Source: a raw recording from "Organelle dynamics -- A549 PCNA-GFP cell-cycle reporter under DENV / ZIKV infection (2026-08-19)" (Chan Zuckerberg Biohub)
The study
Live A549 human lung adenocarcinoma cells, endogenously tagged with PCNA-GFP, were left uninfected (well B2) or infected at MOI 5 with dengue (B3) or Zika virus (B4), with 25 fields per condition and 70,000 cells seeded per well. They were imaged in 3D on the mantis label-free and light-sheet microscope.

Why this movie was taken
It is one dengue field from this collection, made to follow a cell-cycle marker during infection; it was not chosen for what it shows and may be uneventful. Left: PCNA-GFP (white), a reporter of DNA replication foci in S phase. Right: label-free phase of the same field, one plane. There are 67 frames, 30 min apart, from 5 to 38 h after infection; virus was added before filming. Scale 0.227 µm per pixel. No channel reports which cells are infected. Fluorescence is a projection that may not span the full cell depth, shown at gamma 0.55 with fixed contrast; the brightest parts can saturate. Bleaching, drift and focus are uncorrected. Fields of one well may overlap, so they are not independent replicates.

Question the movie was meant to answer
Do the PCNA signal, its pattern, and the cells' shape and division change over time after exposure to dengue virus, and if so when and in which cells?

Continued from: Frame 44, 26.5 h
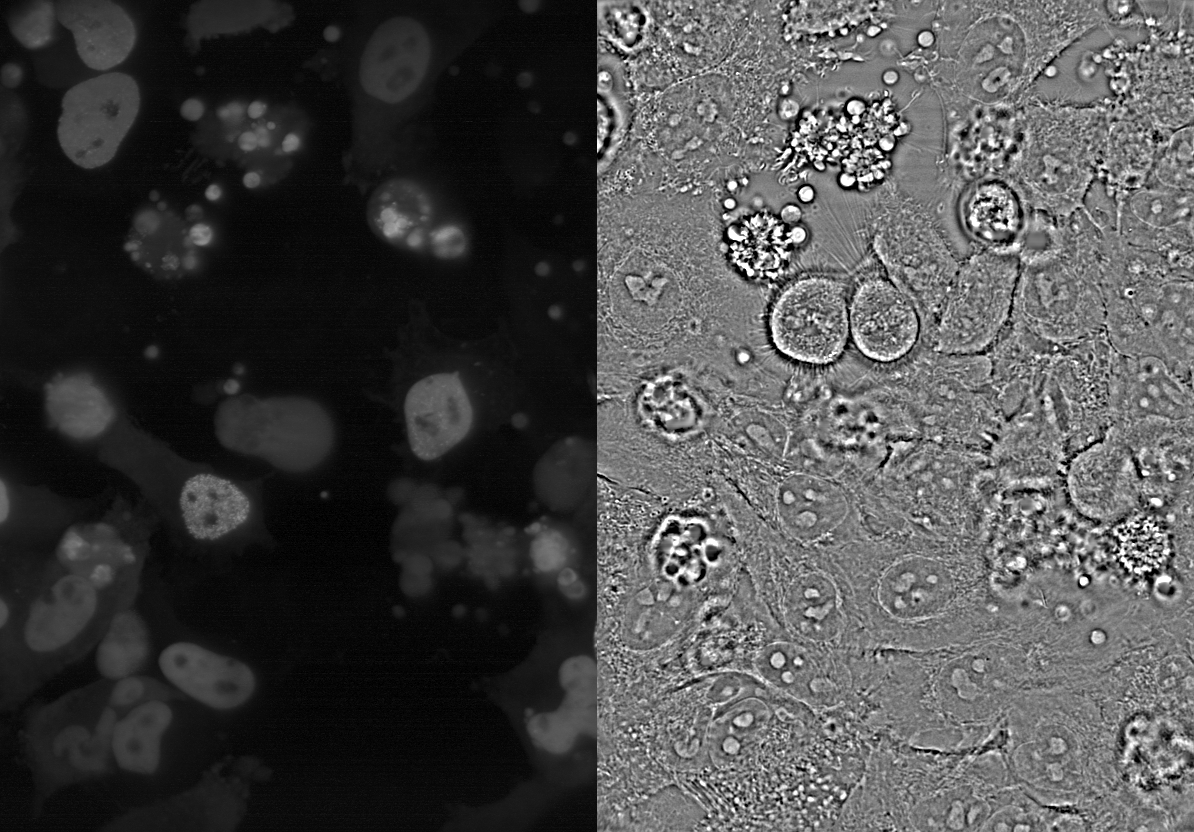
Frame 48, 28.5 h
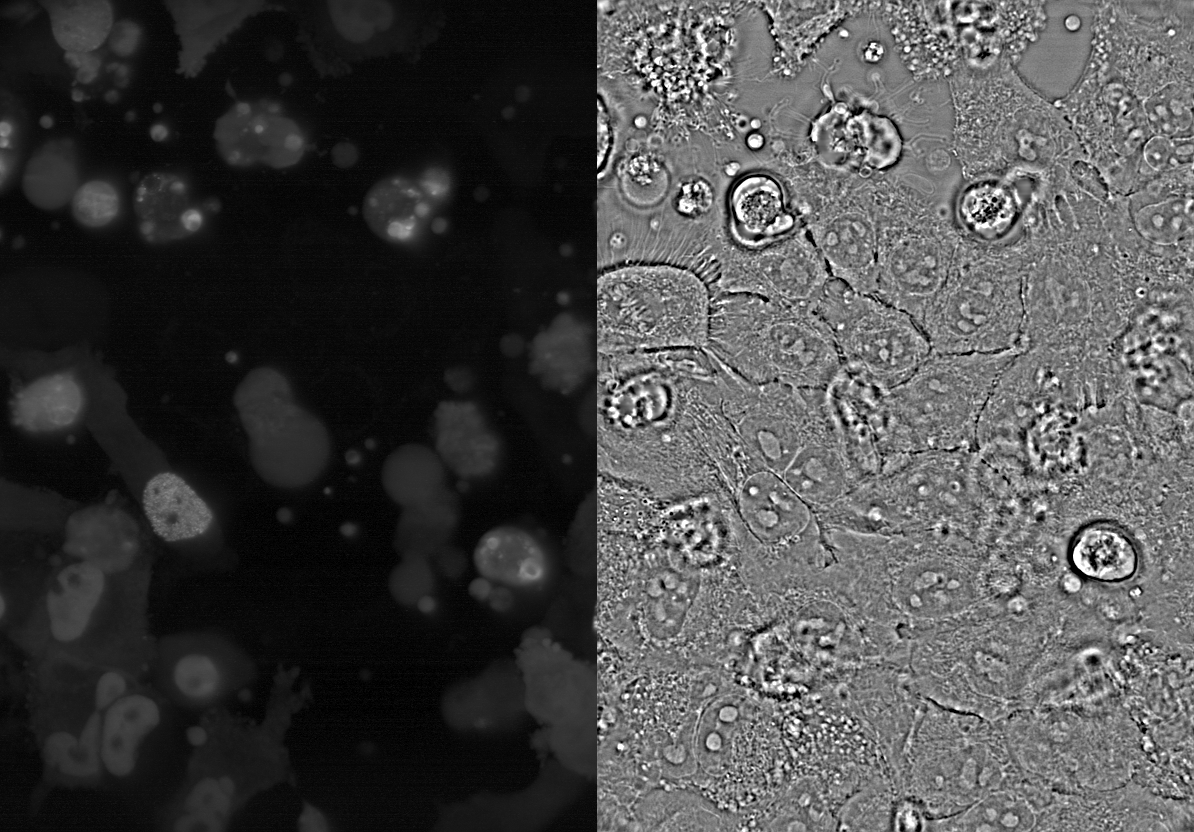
Division and death continue side by side, and recent S-phase history now seems to separate them. The two rounded unlabelled cells become four spreading cells by 27.0 h and show nucleoli by 28.0 h, confirming the suspected paired mitosis. A large left-edge cell then retracts at 28.5 h, leaving retraction fibres around faint chromosome-like streaks. At lower right, what is probably the budded cell, which finished S phase with normal late clusters, rounds with PCNA throughout at 27.0 h and then respreads with ruffles. This fits mitosis about 2.5 h after its last foci, though its daughters are not yet clearly resolved.

The upper-left nucleus that left S phase early at 20.5 h instead contracts at 28.0 h, after 7.5 h without mitosis. The nucleus that I take to be the once-squeezed daughter is intact at 26.5 h but reduced to a shrunken, PCNA-bright core amid blebs at 27.0 h. Its likely sister keeps dense foci, now for 6 h, so daughters of one division reach different fates. A smooth lower-left nucleus contracts at 27.5 h. Older corpses merge their blebs into smooth, PCNA-retaining spheres, probably late apoptotic swelling. Infection remains unassigned.

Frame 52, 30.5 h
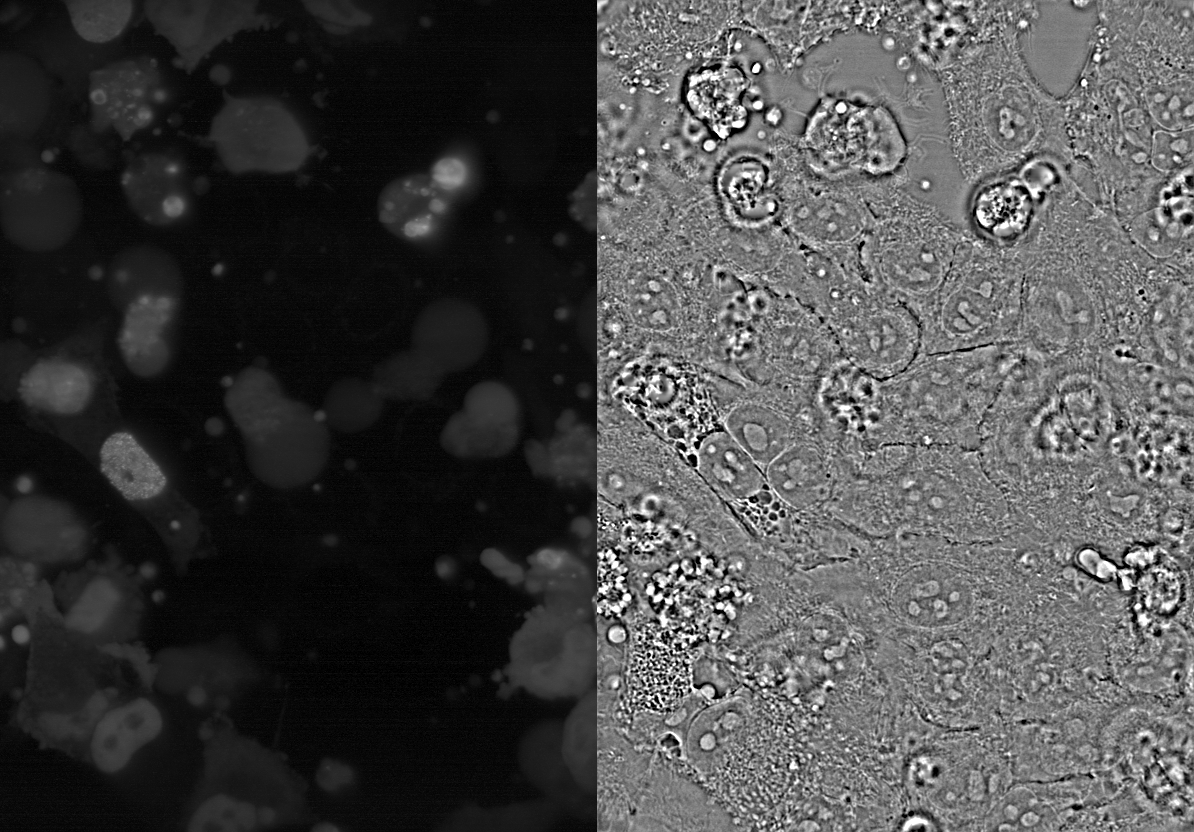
The replicating central daughter now shows cytoplasmic stress while its nucleus stays in S phase. From about 29.5 h phase-visible vacuoles appear around it and by 30.5 h pack both ends of its narrowed body, yet its nuclear boundary and PCNA foci persist. Eight hours is not long for S phase, since uninfected cells in this experiment take about 12 to 20 h. What is unusual is that focus contrast has fallen by about half since 22.5 h, suggesting fewer clamps are engaged at forks, although imaging changes could add to the loss. Vacuoles could be swollen ER or endosomes. Dengue triggers ER stress in A549 cells (PMC2045667), but general stress or a dying neighbour pressed against this cell could look similar. A lower-left cell also turns strongly granular and retracts from 29.5 h.

Division persists. The budded cell's two daughters are distinct by 29.5 h. The retracted left-edge cell respreads and a nucleus with nucleoli is visible there by 30.5 h, supporting mitosis. A lower-right neighbour rounds at 29.0 h around a plate-like streak and appears cleft at 29.5 h, probably dividing.

The smooth lower-right corpse fragments from 29.5 h. A spotted, PCNA-filled body appears abruptly on the left at 30.5 h, probably a drifting corpse. Infection remains unassigned.

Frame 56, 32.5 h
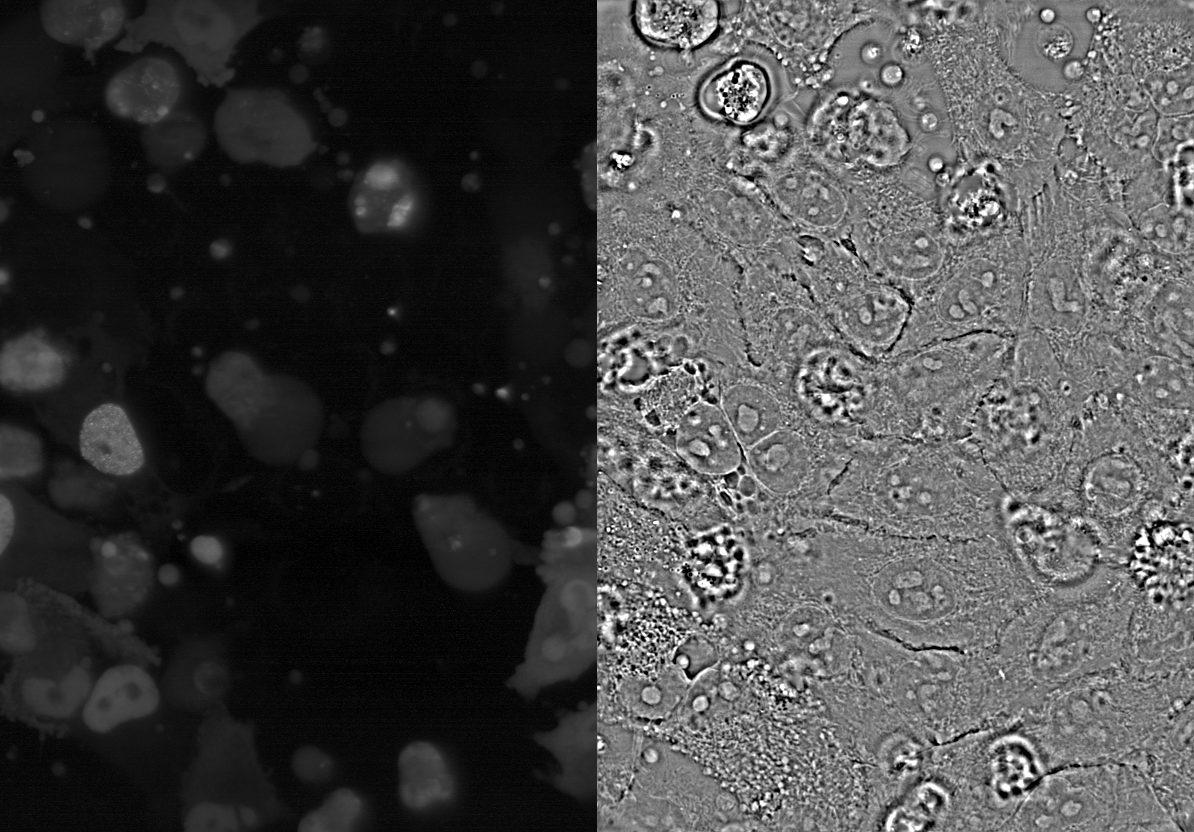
The vacuolated central daughter survives and keeps a fading S-phase pattern. Its vacuoles appear as PCNA-free holes in its own faintly labelled cytoplasm at 31.0 to 31.5 h, so they are inside this cell and not just a corpse lying over it. They become fewer at the lower end by 32.5 h, as that end shortens and the nucleus rounds. Membrane swelling is therefore probably partly reversible, whether viral or general stress. Fine PCNA foci have now lasted about 10 h, still an ordinary length for S phase, but they keep losing contrast where uninfected nuclei at this point would usually be sharpening theirs. Replication therefore seems to be fading and not advancing to late-replicating chromatin.

Dead cells are also losing adhesion. Several smooth or spotted PCNA-filled bodies shift, appear or vanish between frames, including a drop-shaped one first seen at 32.0 h, so these arrivals cannot be counted as new deaths here. Living neighbours extend granular cytoplasm into much of the upper gap, probably resealing the layer. No clear new mitosis is visible, and infection remains unassigned.

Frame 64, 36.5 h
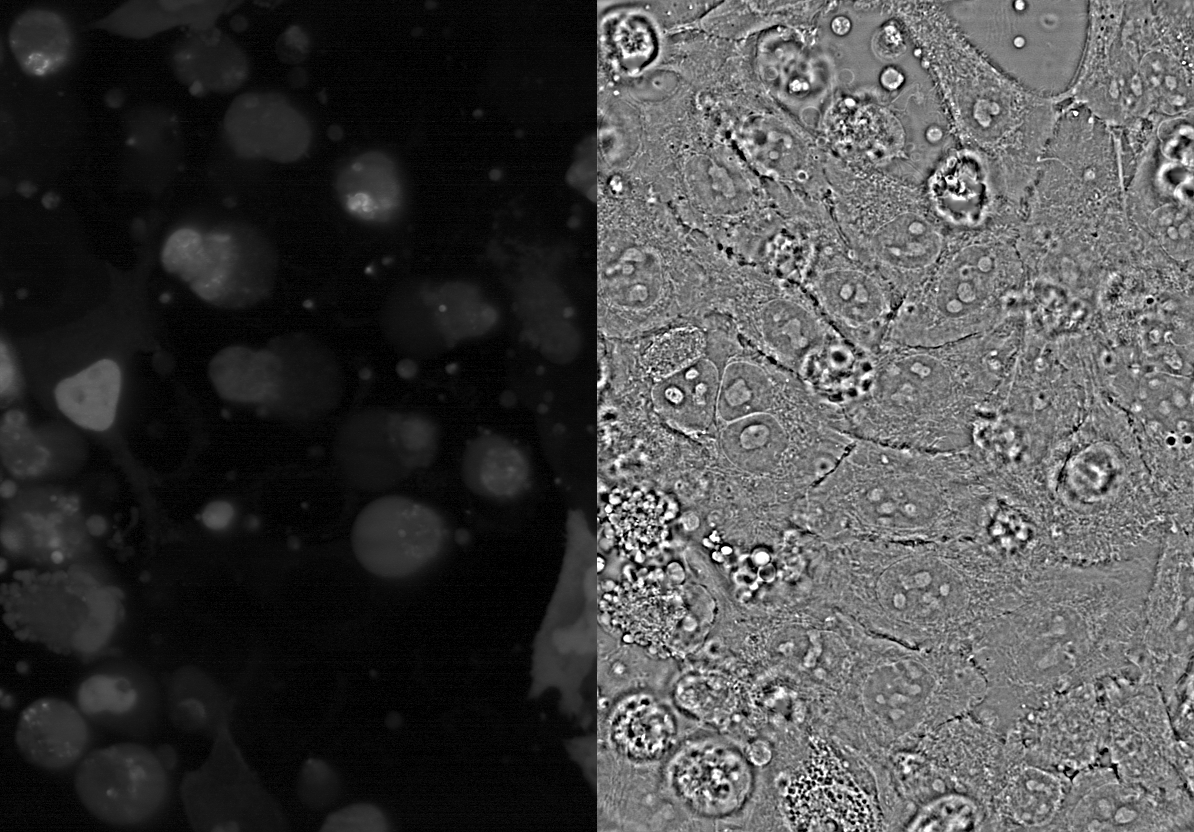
The central daughter has left its S-phase pattern and recovered from its cytoplasmic stress. Fine PCNA foci still fill its nucleus at 33.0 h, fade at 33.5 h, and by 34.0 h the clamp is smooth around clear nucleoli and stays so to 36.5 h, while the vacuoles clear. S phase thus ended after about 11 h, slightly shorter than in any uninfected cell followed, and without the late clusters those cells all show. It is the fourth nucleus in this field to do so, which favours an aborted or incomplete replication over a merely slow one, though DNA content is not reported. No mitosis follows within about 2.5 h.

A left-edge neighbour, whose smooth, nucleolated nucleus is intact at 35.0 h, is shrunken and bright at 36.0 h and replaced by speckled, blebbing remains at 36.5 h, consistent with apoptosis outside S phase. The granular lower-left cell just below also contracts into blebs, so its earlier retraction probably preceded death.

Two neighbouring unlabelled lower-right cells round in turn. One holds bar-like chromosomes at 34.5 h, and the other rounds at 35.5 h and is two ruffled bodies at 36.0 h. Division therefore persists late; infection remains unassigned.

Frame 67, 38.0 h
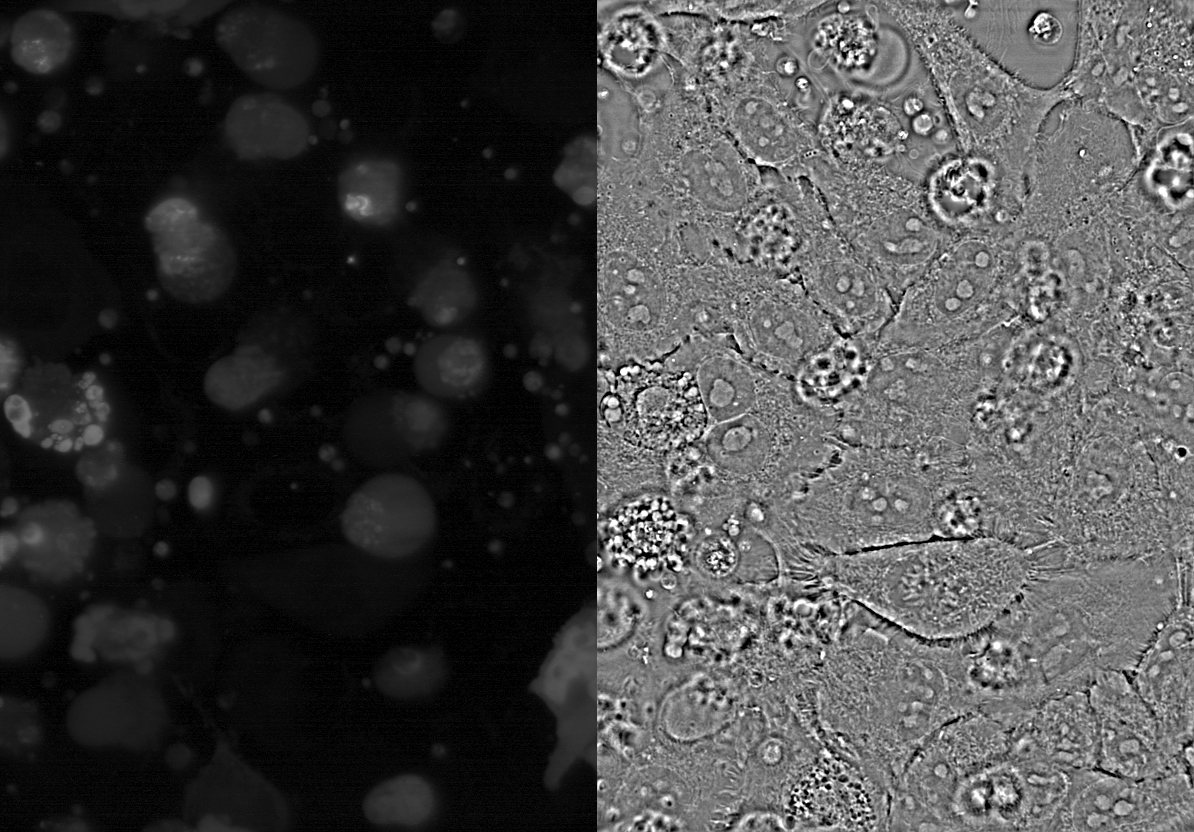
The central daughter that left S phase early dies, so its recovery was temporary. Its smooth nucleus, intact at 36.5 h, is smaller and angular by 37.0 h as blebs crowd its body. By 37.5 h PCNA has moved into peripheral blebs, and by 38.0 h it fills many bright vesicles around a PCNA-poor centre. This fits apoptotic contraction with loss of the nuclear barrier. Death came about 3 h after its foci vanished, without a visible mitosis. All four nuclei seen here to leave S phase without late clusters have now died this way, perhaps from incomplete replication or from the same stress that ended it.

Below the centre, a dimly labelled cell still shows nucleoli at 37.5 h. By 38.0 h it has retracted into a spindle trailing retraction fibres, its nucleoli have faded and faint PCNA fills the body, suggesting nuclear envelope breakdown at mitotic entry.

Replication, division and apoptosis-like death thus coexisted for most of the film, with deaths accumulating from about 16 h. Three uninfected fields filmed the same way stay largely intact to 38 h, and two other dengue fields decline like this one, so the deaths go with virus exposure, although no marker shows which cells are infected.

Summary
PCNA clamps gather into foci at replication forks, disperse when synthesis ends, and spread through the cell when the nuclear envelope opens at mitosis. From 5 to about 15 h, the labelled A549 cells ran through this cycle. Large late-S clusters formed and cleared within about 30 min (6.5–7.0, 10.0–10.5 and 14.5–15.0 h), new S phases began (8.5 and 12.0 h), and labelled cells divided by 11.5 and 12.5 h, with more at 17.0, 18.5 and 27.0 h. G2 varied from 1–1.5 h to about 9 h.

From about 16 h, cells shrank, blebbed and released nuclear PCNA, consistent with apoptosis, though no caspase marker confirms it. Deaths accumulated, leaving gaps that living neighbours partly covered by 32.5 h. S phase also changed. Four labelled nuclei lost their foci (20.5, 20.5, 23.0 and 34.0 h) without forming late clusters, and all four died without dividing within about 2 to 8 h. By 38.0 h most PCNA-GFP sits in rounded or fragmented remains, while a largely unlabelled, spread layer survives, with one dim cell probably entering mitosis.

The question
Largely answered for the well, not for single cells. PCNA pattern, shape and survival all change. Before about 16 h, cycling looks ordinary. Afterwards blebbing and dead material grows to cover roughly 6–10% of the phase image from 25 h on, compared with about 1% or less at the times sampled in three uninfected fields filmed the same way; two other dengue fields decline similarly. Deaths strike cells in S phase (17.0 h), newborn G1 cells (16.0 h), a cell that never replicated in 19.5 h (25.0 h) and others with smooth nuclei (26.0, 36.0 h). After 18 h, 13 of 20 S-phase exits tracked in three dengue fields lacked the late-S sharpening that all 29 uninfected exits showed. Divisions persist (24.5, 27.0, 36.0 h), so there is no uniform arrest. Focus-bearing nuclei are gone here by 38.0 h, but remain in the other dengue fields, so their loss here reflects mainly labelled-cell death. Infection status of each cell is unknown, each condition is one well, and dengue fields may overlap. Bleaching and drift limit intensity comparisons.

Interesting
1. S phase seems to end early in some dengue-exposed cells. The bouts lasted about 9–12 h, against 12.5–21.5 h in uninfected cells, and skipped late clusters, whereas the budded cell here took 14.5 h, formed clusters and divided. Checkpoint-blocked late origins can erase late PCNA patterns, but in HeLa that lengthened S phase (PMC3447815), so clamp unloading or failing protein synthesis may fit better. Moderate confidence in the pattern, low in the cause. Test with EdU, DNA content, phospho-Chk1 and viral antigen in the same cells.

2. Reporter-bright cells seem to die preferentially: few living ones remain at 38.0 h beside many unlabelled survivors. Uninfected reporter cells survive the same filming, so GFP or light alone does not explain it; bright and dark cells may differ in permissiveness. Unlabelled deaths are harder to spot, and one was seen at 18.0 h. Moderate confidence. Stain viral antigen and caspase activity by GFP level.

3. Both daughters of the 11.5 h division died without entering S phase, at 16.0 and 26.0 h, and the 12.5 h daughters died at about 27.0 and 37–38 h. Sisters thus share an outcome but not its timing. Low confidence: two pairs, one with uncertain identity. Compare sister death times across infected fields with those of unrelated neighbours.

